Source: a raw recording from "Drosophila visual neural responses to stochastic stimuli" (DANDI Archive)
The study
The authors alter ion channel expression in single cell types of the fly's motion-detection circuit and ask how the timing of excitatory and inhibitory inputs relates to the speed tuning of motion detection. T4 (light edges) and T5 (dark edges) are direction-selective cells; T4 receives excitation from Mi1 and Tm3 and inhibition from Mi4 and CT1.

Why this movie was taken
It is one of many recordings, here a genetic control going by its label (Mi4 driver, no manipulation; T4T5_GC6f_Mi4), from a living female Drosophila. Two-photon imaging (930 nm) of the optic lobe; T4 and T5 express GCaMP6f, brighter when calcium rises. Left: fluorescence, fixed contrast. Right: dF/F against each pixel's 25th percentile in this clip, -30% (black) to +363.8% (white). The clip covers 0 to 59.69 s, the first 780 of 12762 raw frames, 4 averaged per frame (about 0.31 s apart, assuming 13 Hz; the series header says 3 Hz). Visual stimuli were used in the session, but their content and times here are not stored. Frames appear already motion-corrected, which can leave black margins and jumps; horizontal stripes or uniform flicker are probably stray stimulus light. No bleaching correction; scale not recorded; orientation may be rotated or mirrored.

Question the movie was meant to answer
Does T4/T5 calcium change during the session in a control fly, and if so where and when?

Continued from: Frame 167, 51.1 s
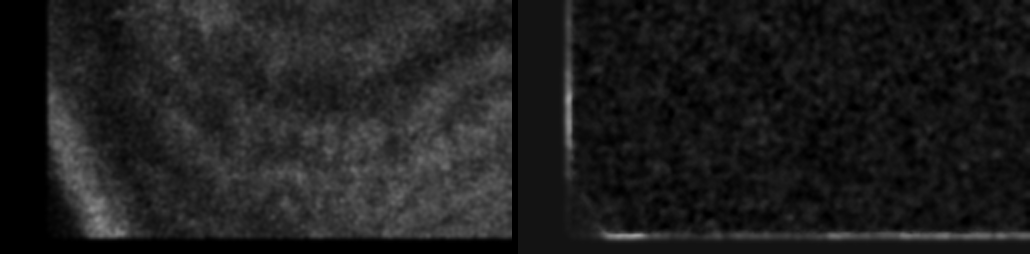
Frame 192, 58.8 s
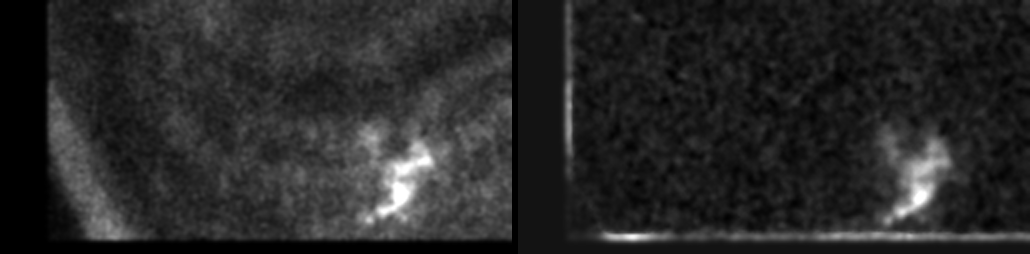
T4/T5 neurites have entered a fifth bout of calcium activity after more than nine seconds at rest. No group stands out from 49.8 to 57.8 s. A faint trace appears at 58.2 s, and by 58.8 s one branched group in the broad field is strongly active. Its calcium is highest in a swollen segment and continues into a thin, beaded end, while two branches on the other side are weaker. These may be varicose terminals of several neighbouring columns.

This is the same group, branch for branch, that opened the first bout at 9.5 to 10.5 s. It stayed silent in the two bouts that came with a darkening screen. The background offset is starting to climb again, so the same light edge is probably being shown a second time, driving T4 at the same place in visual space. The rest of the broad field and the crescent stay quiet, so tissue movement cannot explain so confined a rise.

Onset comes 12 s after the fourth bout and about 48.7 s after the first, close to four times 12.2 s. The uneven gaps between bouts may therefore come from edges entering at different places, with stimuli delivered at a steady pace.

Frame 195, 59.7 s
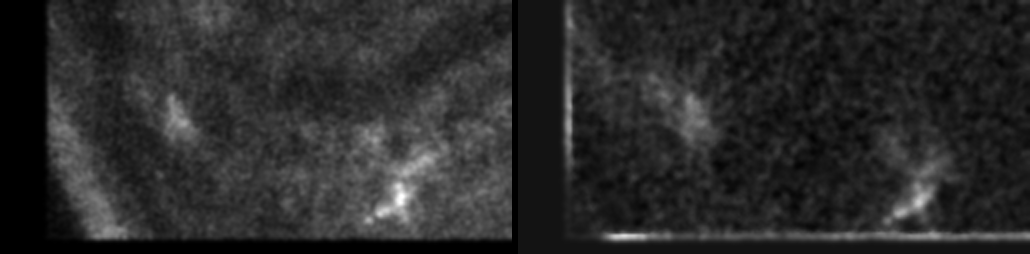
The fifth T4/T5 bout is passing from its first group to a second, separate one as the clip ends. The branched group is still gaining calcium up to 59.1 s, mostly in its middle branches, then fades in place. By 59.7 s those branches have nearly cleared while the swollen segment and beaded end stay moderately active. These varicosities were probably released later or had accumulated more calcium.

At 59.7 s an elongated group much nearer the crescent fires from baseline within about 0.3 s, with a weaker tail toward the crescent. The neurites between stay quiet and the layers hold their position. In the first bout the same jump, between the same two places, took about 1.3 s from onset to onset; here it takes about 1.5 s. So close a replay, with the background offset rising again, argues strongly for a repeated light edge over spontaneous activity. Whether the wave and the crescent's response follow, as they did then, lies beyond the clip.

In this control fly, then, T4/T5 calcium changes in five brief, localised bouts separated by rest and tied to changes in screen brightness. Edge polarity can be inferred, but without stimulus records the true direction and speed tuning cannot.

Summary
T4 and T5 compare excitatory and inhibitory inputs whose timing differs across space, so they respond best to edges moving in a preferred direction; GCaMP6f reports the resulting calcium. In this control fly they rested at low calcium, interrupted by five brief bouts, after a weak rise in the first second. In the first (9.5 to 13.5 s), activity jumped between two groups, then advanced stepwise away from the crescent, while a separate wave ran along the crescent. The second (23.1 to 25.2 s) followed the same arc and direction. The third (33.5 to 36.3 s) and the weaker fourth (46.2 to 48.6 s) ended in waves toward the crescent, in a deeper band of neuropil. The fifth, from 58.2 s, repeated the opening of the first and was still active when the clip ended. A uniform background, probably stray screen light, rose with bouts one, three and five and fell with two and four. Light edges, mainly through T4, and dark edges, mainly through T5, therefore probably drove them in turn, though no stimulus record confirms this.

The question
Yes, T4/T5 calcium changes, and the movie answers where and when clearly within this plane, though only partly for the session, since the clip covers its first minute. At 7.7 s the neuropil is quiet; at 12.0 s a travelling patch in the broad field and the crescent are both strongly active; at 13.5 s only residues remain. At 23.7 s the crescent-facing arc is active, at 35.1 s a group in the deeper band and the crescent, and at 59.7 s two separate groups. The discrete sites argue against movement or stray light as their source. Layer identity and the exact stimuli remain unconfirmed.

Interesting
1. Waves moving in opposite directions use different bands of neuropil, and light and dark edges moving the same way share a band. This is what lobula plate layers with opposite preferred directions, each shared by T4 and T5, would show. I am fairly sure of the separation and moderately sure of its meaning. Edges of known direction and polarity would test it.

2. The crescent responds in the two completed bouts with a brightening screen, up to about 160% and then 45%, and its wave reverses with the broad field's. It stays silent in both bouts with a darkening screen. It is probably the medulla layer of T4 dendrites. The responses are sure, the identity is not; a T4-only driver would settle it.

3. The same branched group opens the first and fifth bouts, 48.7 s apart, with nearly the same pattern, and the same second site follows 1.3 to 1.5 s later. The same terminals were almost certainly driven twice. Four bouts in that time suggest an edge about every 12 s; the saved stimulus file would confirm it.

